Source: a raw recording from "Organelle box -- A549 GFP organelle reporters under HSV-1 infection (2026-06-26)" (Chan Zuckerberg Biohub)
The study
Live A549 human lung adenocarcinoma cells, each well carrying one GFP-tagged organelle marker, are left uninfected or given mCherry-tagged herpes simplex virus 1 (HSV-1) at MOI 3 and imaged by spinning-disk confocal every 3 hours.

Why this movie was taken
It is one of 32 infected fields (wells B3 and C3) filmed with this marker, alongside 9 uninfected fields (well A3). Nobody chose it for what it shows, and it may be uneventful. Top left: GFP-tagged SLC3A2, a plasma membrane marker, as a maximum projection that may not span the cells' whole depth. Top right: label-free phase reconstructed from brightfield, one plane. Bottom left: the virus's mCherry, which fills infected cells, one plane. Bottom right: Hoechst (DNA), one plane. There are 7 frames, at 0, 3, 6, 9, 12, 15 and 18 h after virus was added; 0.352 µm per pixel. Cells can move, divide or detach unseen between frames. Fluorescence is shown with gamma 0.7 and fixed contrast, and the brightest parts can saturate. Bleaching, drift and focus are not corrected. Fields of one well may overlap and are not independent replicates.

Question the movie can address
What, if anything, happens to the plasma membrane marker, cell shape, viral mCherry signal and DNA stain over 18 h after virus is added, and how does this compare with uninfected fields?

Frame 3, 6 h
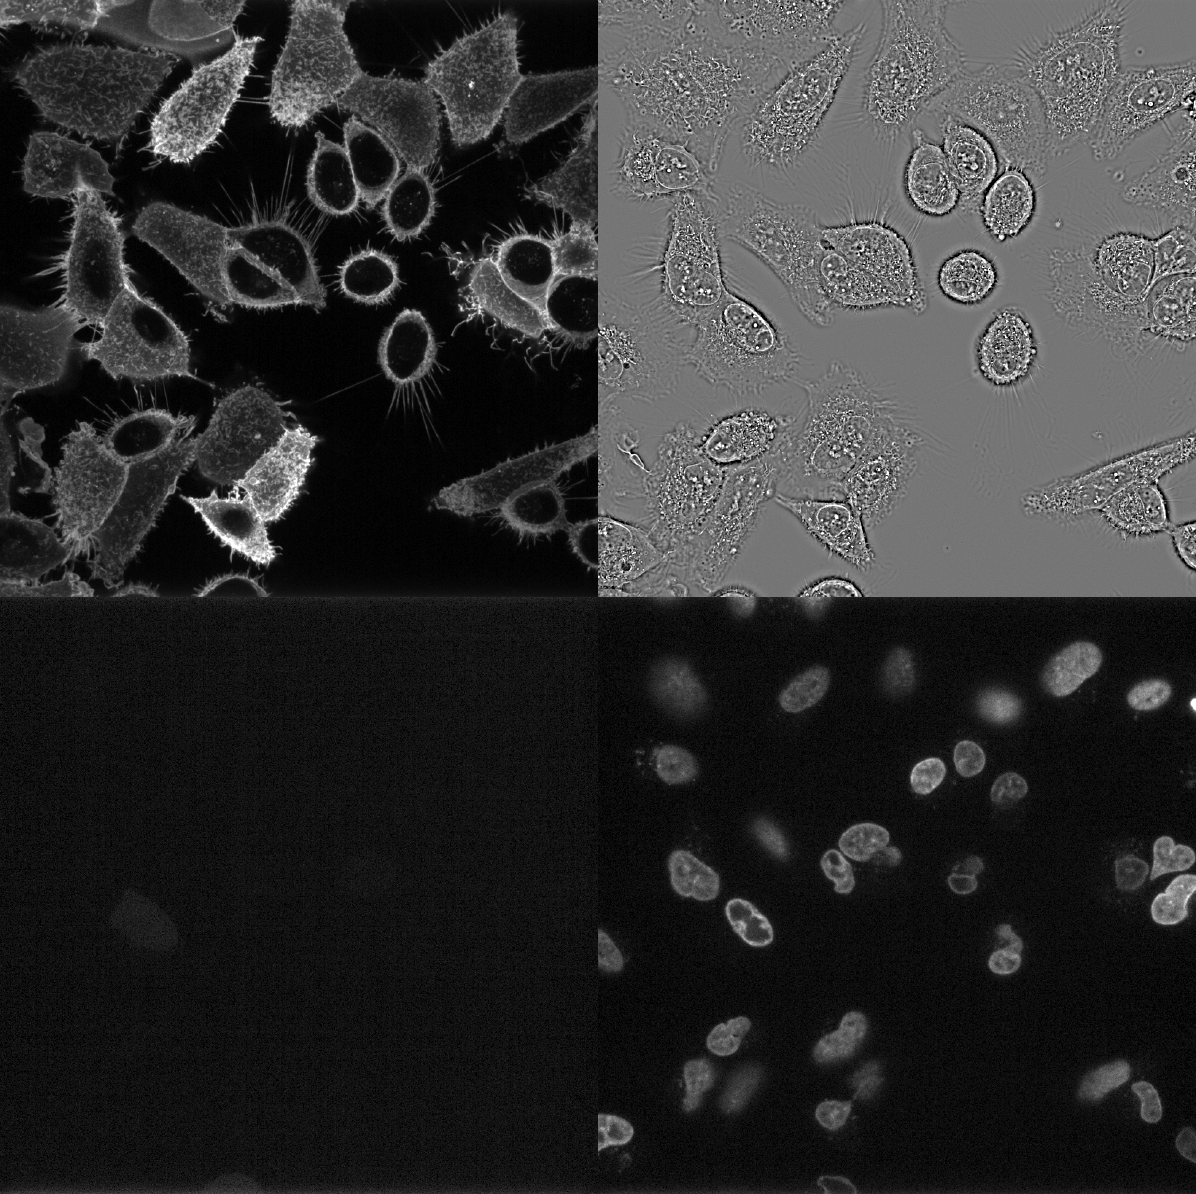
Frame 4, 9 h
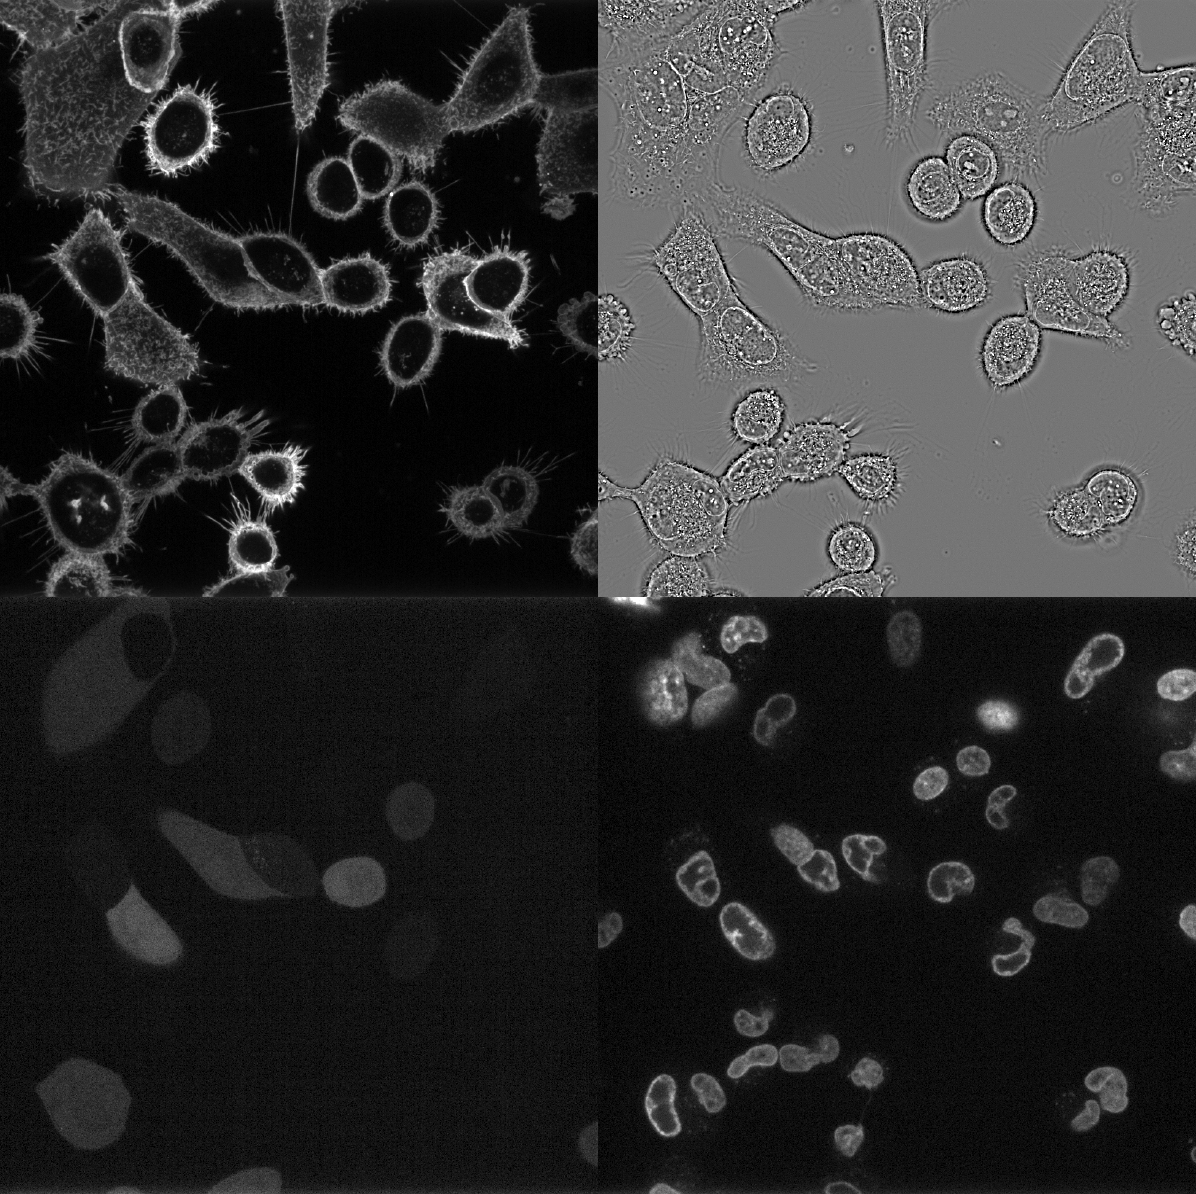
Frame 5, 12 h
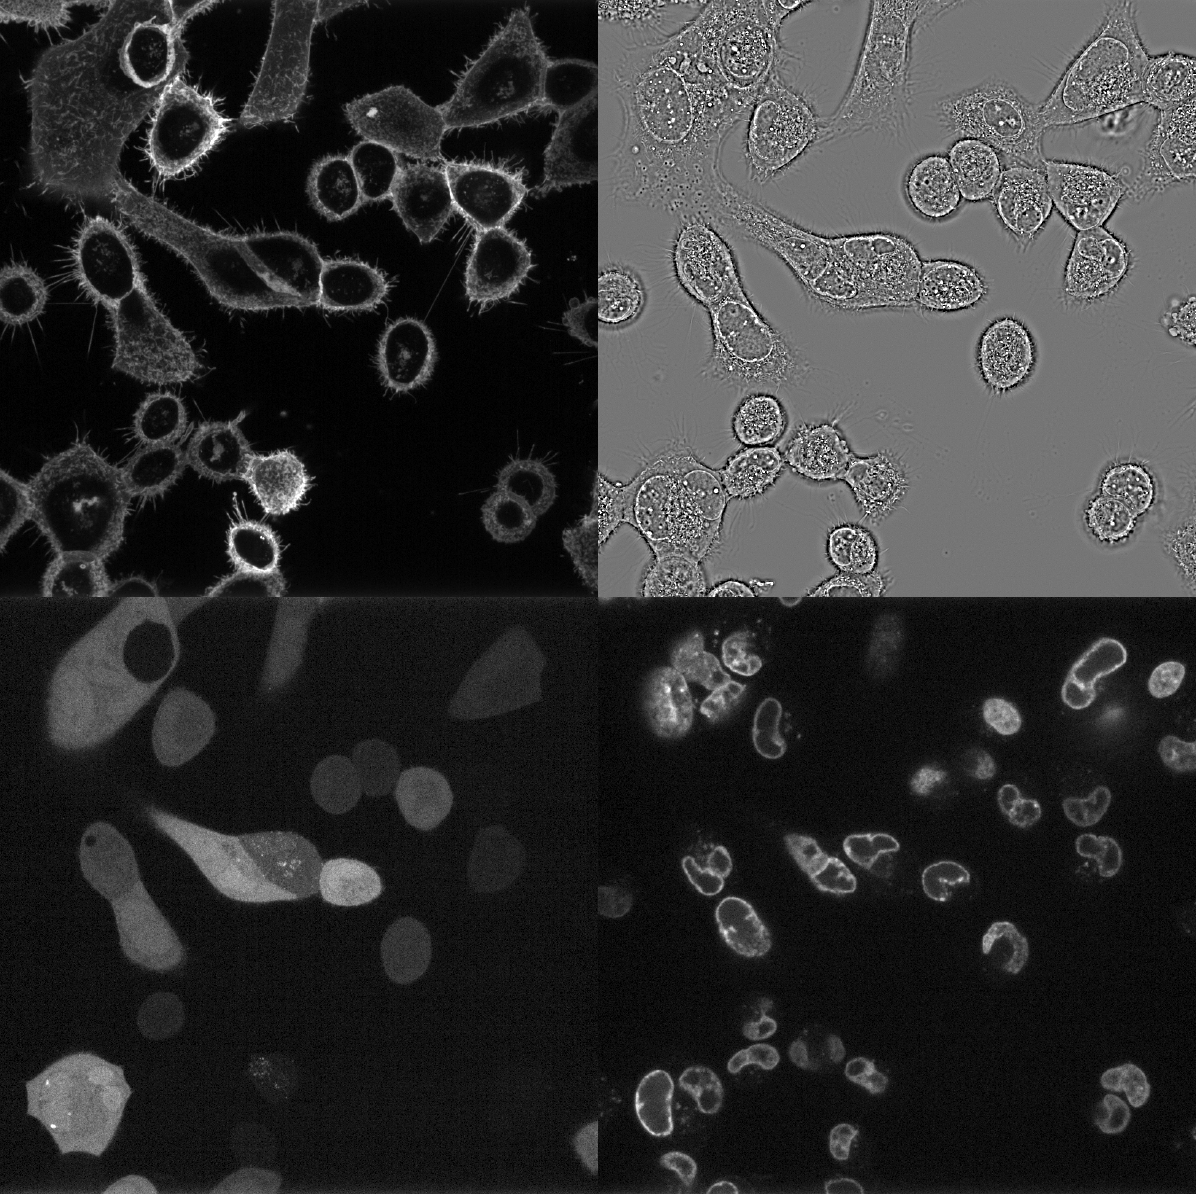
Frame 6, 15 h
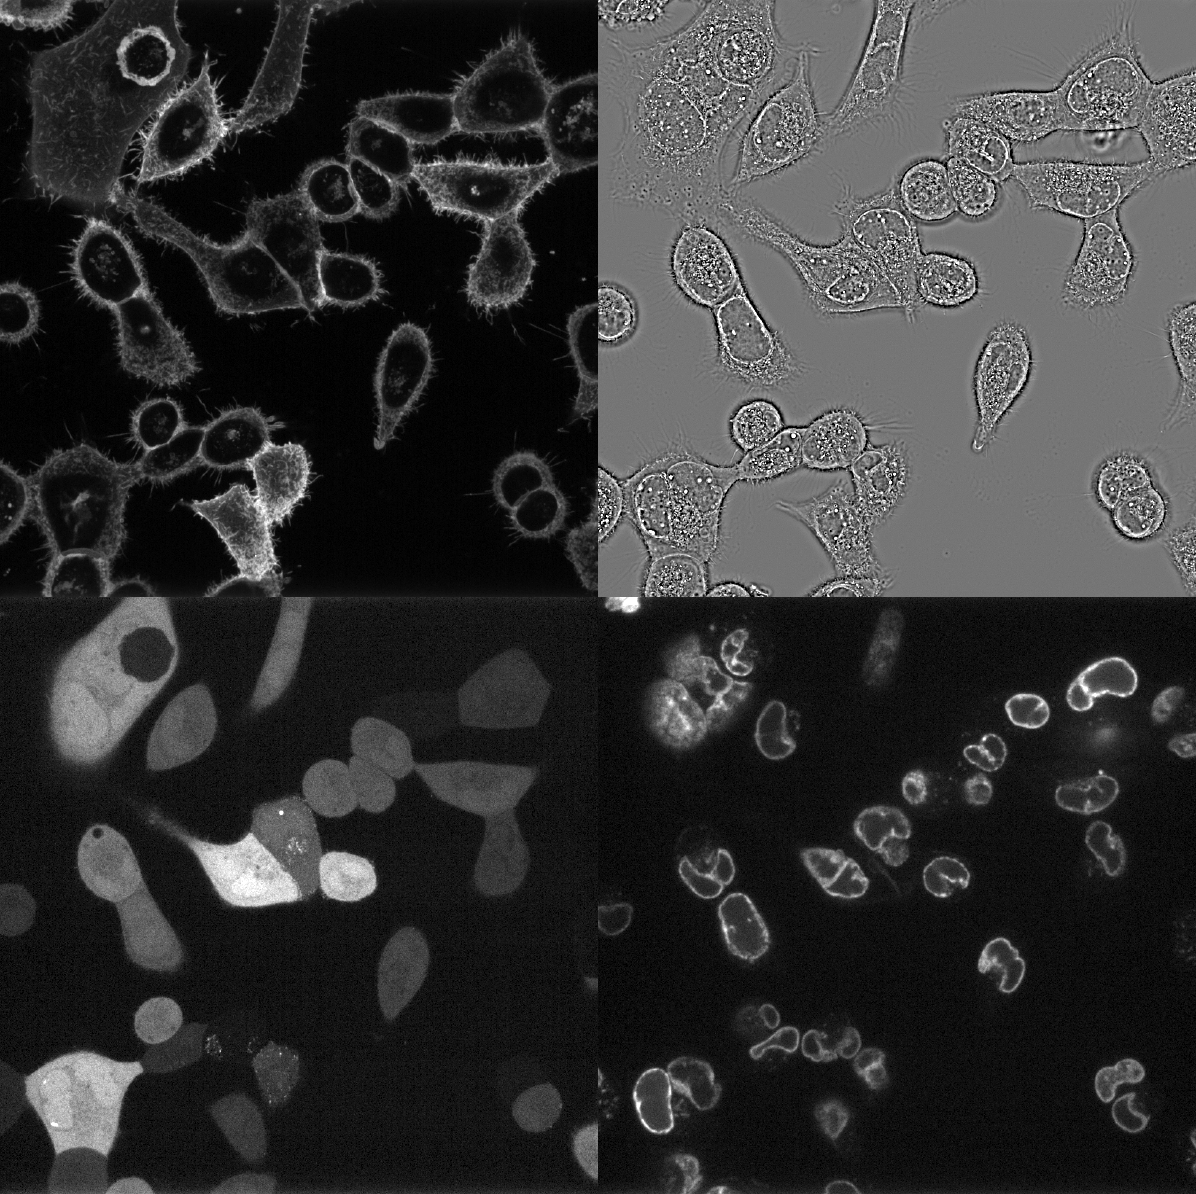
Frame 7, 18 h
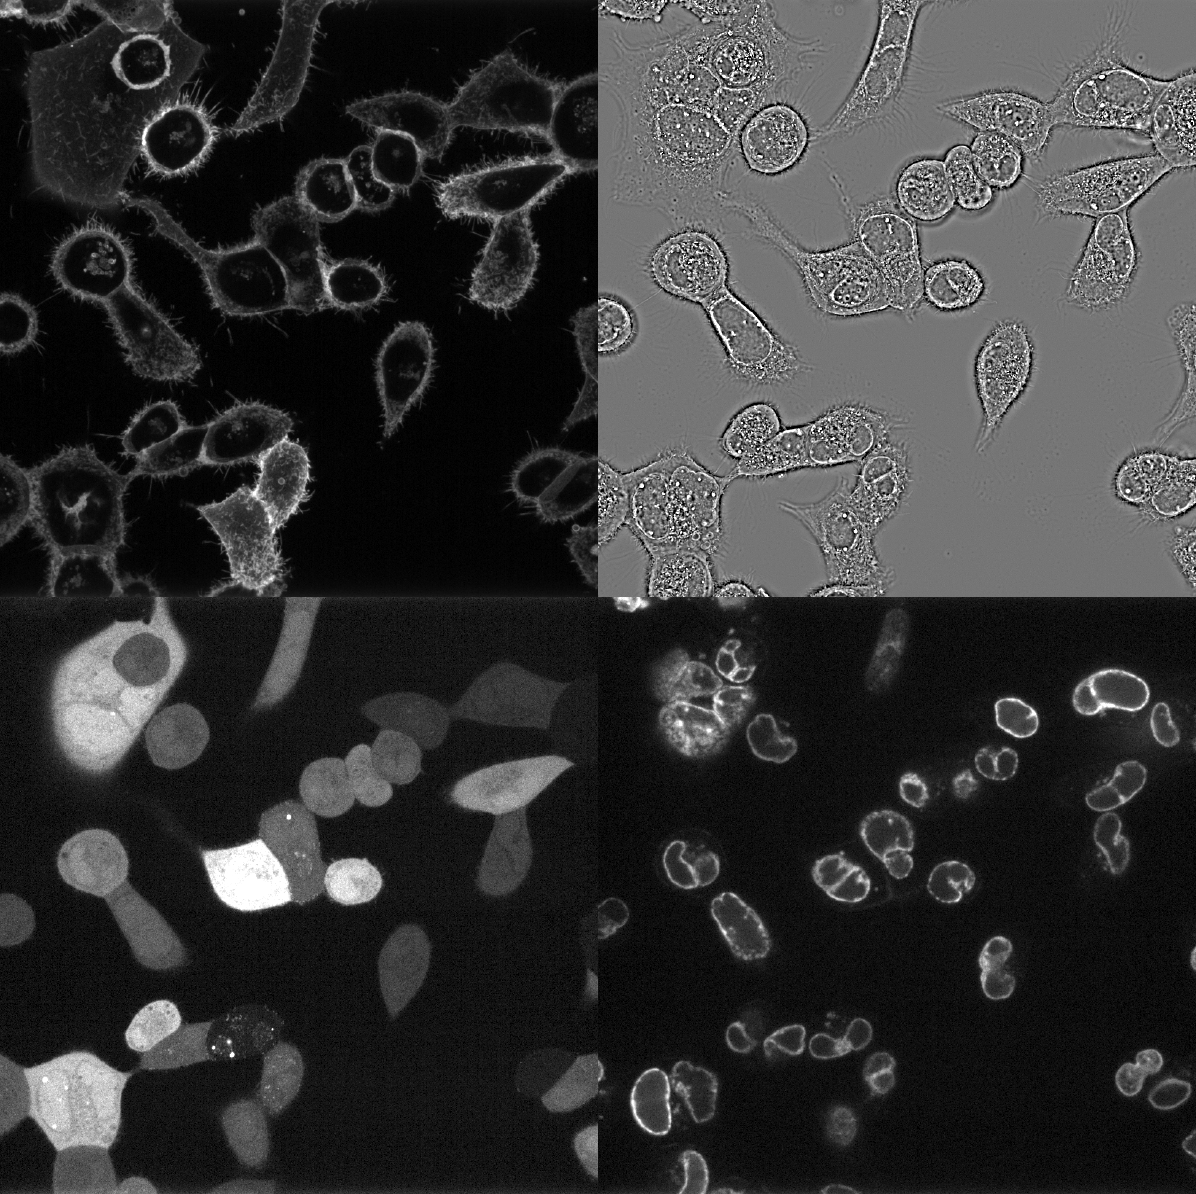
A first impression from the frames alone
SLC3A2 builds up in persistent juxtanuclear bodies while surface signal falls. Seen: a bright branched SLC3A2 body lies between two nuclei from 9 h to 18 h, and other cells gain clumps or ring-like structures, one in the notch of a crescent nucleus. Field-wide surface signal declines. Known: HSV-1 remodels Golgi and endosomal membranes for secondary envelopment. Inference: SLC3A2 may be caught in a recycling or envelopment compartment, or newly made protein may be blocked on its way to the surface. Thinner peripheral signal in rounded cells could simply unmask a normal internal pool.

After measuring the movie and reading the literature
Surface protein gathers inside rounded, herpes-exposed cells
In 25 of 30 position-linked, already rounded cells from herpes-exposed wells, more of the surface protein SLC3A2 was seen in internal clumps or rings at 12-18 hours than at 6 hours, but whether the virus causes this is untested because almost no uninfected cells showed their interiors.

The missing test comes first: infection cannot be separated from rounding. Two uninfected movies gave four usable dark interiors; two had detected bodies, and one, a retracting cell at 15 h, clearly holds a branched SLC3A2 body. No compartment marker or pulse label exists. Cause and mechanism are therefore untested.

The named object is real. In the binucleate cell, bright patches at 9 h become a branched body between the nuclei. It does not build up: its peak falls from 0.63 to 0.40 and its area ends near where it began; before 9 h the interior is hidden. Another cell (B3_14) has a bright blob with tubules at 3 h, before visible mCherry. The showpiece is probably not specific to infection.

The broader time trend is firmer. Among dark interiors in four infected fields, those with bodies rose from 11/50 at 6 h to 31/42 at 15 h and 24/31 at 18 h, in all four fields. Of 30 cells already open at 6 h, 25 rose and 4 fell; 16 of 17 that began with no body gained one. Stricter links give 16 of 18 up, and area-matched ones 9 of 11. Simple unmasking does not readily explain these.

Several results count against a clean story. Windows at 0 and 3 h had bodies more often (4/5, 10/23) than at 6 h. Small windows show no rise, and body area follows window area at 9-12 h. The mCherry correlation disappears at 18 h. Bodies are not measurably closer to the nucleus than other cytoplasm.

Could the projection make this? In part. It lacks some upper and lower membrane, so it exposes interiors only in rounded cells, and a depth shift could bring bodies into view. Stable window area and the area-matched links weaken this but do not exclude it; only the full stacks can. Saturation is negligible.

The surface decline is mostly lost coverage as cells round (0.67 to 0.29). Rim signal in linked cells fell to about 0.75; bleaching and depth are not excluded, though uninfected foreground means show no comparable common fall.

No paper accompanies the record. The nearest opened work, PMC7948757, already shows endosomes gathering near the nucleus in HSV-1 infection. What remains new is the SLC3A2 cargo in A549 cells, as a trend in four fields from two infected wells. It deserves a check in the full stacks with rounded uninfected cells, but not a claim of viral diversion.

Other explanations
1) Unmasking of a normal pool: about 0.25 for the trend, 0.6 for the bright branched body. For: flat cells hide their interiors; an uninfected retracted cell has a branched body; a B3_14 cell has a bright blob with tubules at 3 h, before visible mCherry. Against: 16 of 17 linked windows with no body at 6 h later had one.
2) Section or focus shift: the projection may not span the cell, and a shift can bring the perinuclear plane in. About 0.25 as main cause. For: small windows show no rise; body area follows window area at 9-12 h. Against: median window area is stable (1456 to 1497 px, 6 to 18 h) and area-matched strict links still show 9 up, 1 down.
3) Surface folds or overlapping neighbours, projected inwards: about 0.1. For: some bright lines are cell contacts. Against: many later bodies look like closed rings apart from the rim.
4) Prolonged rounding, stress or dying-cell vacuolation without a specific viral step: about 0.25; untested.
5) Secondary-envelopment compartment specifically: about 0.15; no viral envelope marker.
These overlap and do not sum to one.

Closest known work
Nearest: PMC7948757 (opened, passages): in HSV-1-infected fibroblasts early endosomes gather at the gC-rich juxtanuclear region, Golgi fragments late, cells round and nuclei indent. Same place and general sequence; different cells and markers, and late endosomes respread there. Left as new: only the SLC3A2-GFP cargo in A549 cells, as a time trend.
PMC9262197 (opened, passages): more juxtanuclear vesicles in HSV-1-infected U2OS cells; vesicle identity unknown.
PMC8262985 (opened, passages): HSV-1 uses transferrin-receptor-positive recycling membranes for envelopment; not SLC3A2.
PMC7539533 (opened, passages): HSV-1 surface proteome at 6 h; my text search returned no passage naming SLC3A2/CD98/4F2/SLC7A, tables not seen.
PMC11430300 (opened, passages): surface glycoproteins labelled with WGA gather in the HCMV assembly compartment; different virus.
PMC9418156 (abstract only): CD98 trafficking without virus.
Searches for SLC3A2/CD98 relocation in HSV-1 found none; proteome tables could still contain it.

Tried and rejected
A first window measure without a darkness cut-off gave apparent bodies in uninfected cells; those windows were mostly dim surface membrane (median about 0.05-0.06), so it was replaced by the strict cut-off, which leaves too few control windows. Distance to the Hoechst outline did not separate bodies from other cytoplasm, so 'juxtanuclear' rests on viewing. Field-mean GFP was rejected as a measure of surface loss because coverage halves. Steady build-up in the binucleate cell was rejected. Loose links were rechecked with strict, area-matched links and three body thresholds; the direction held, with fewer cells.

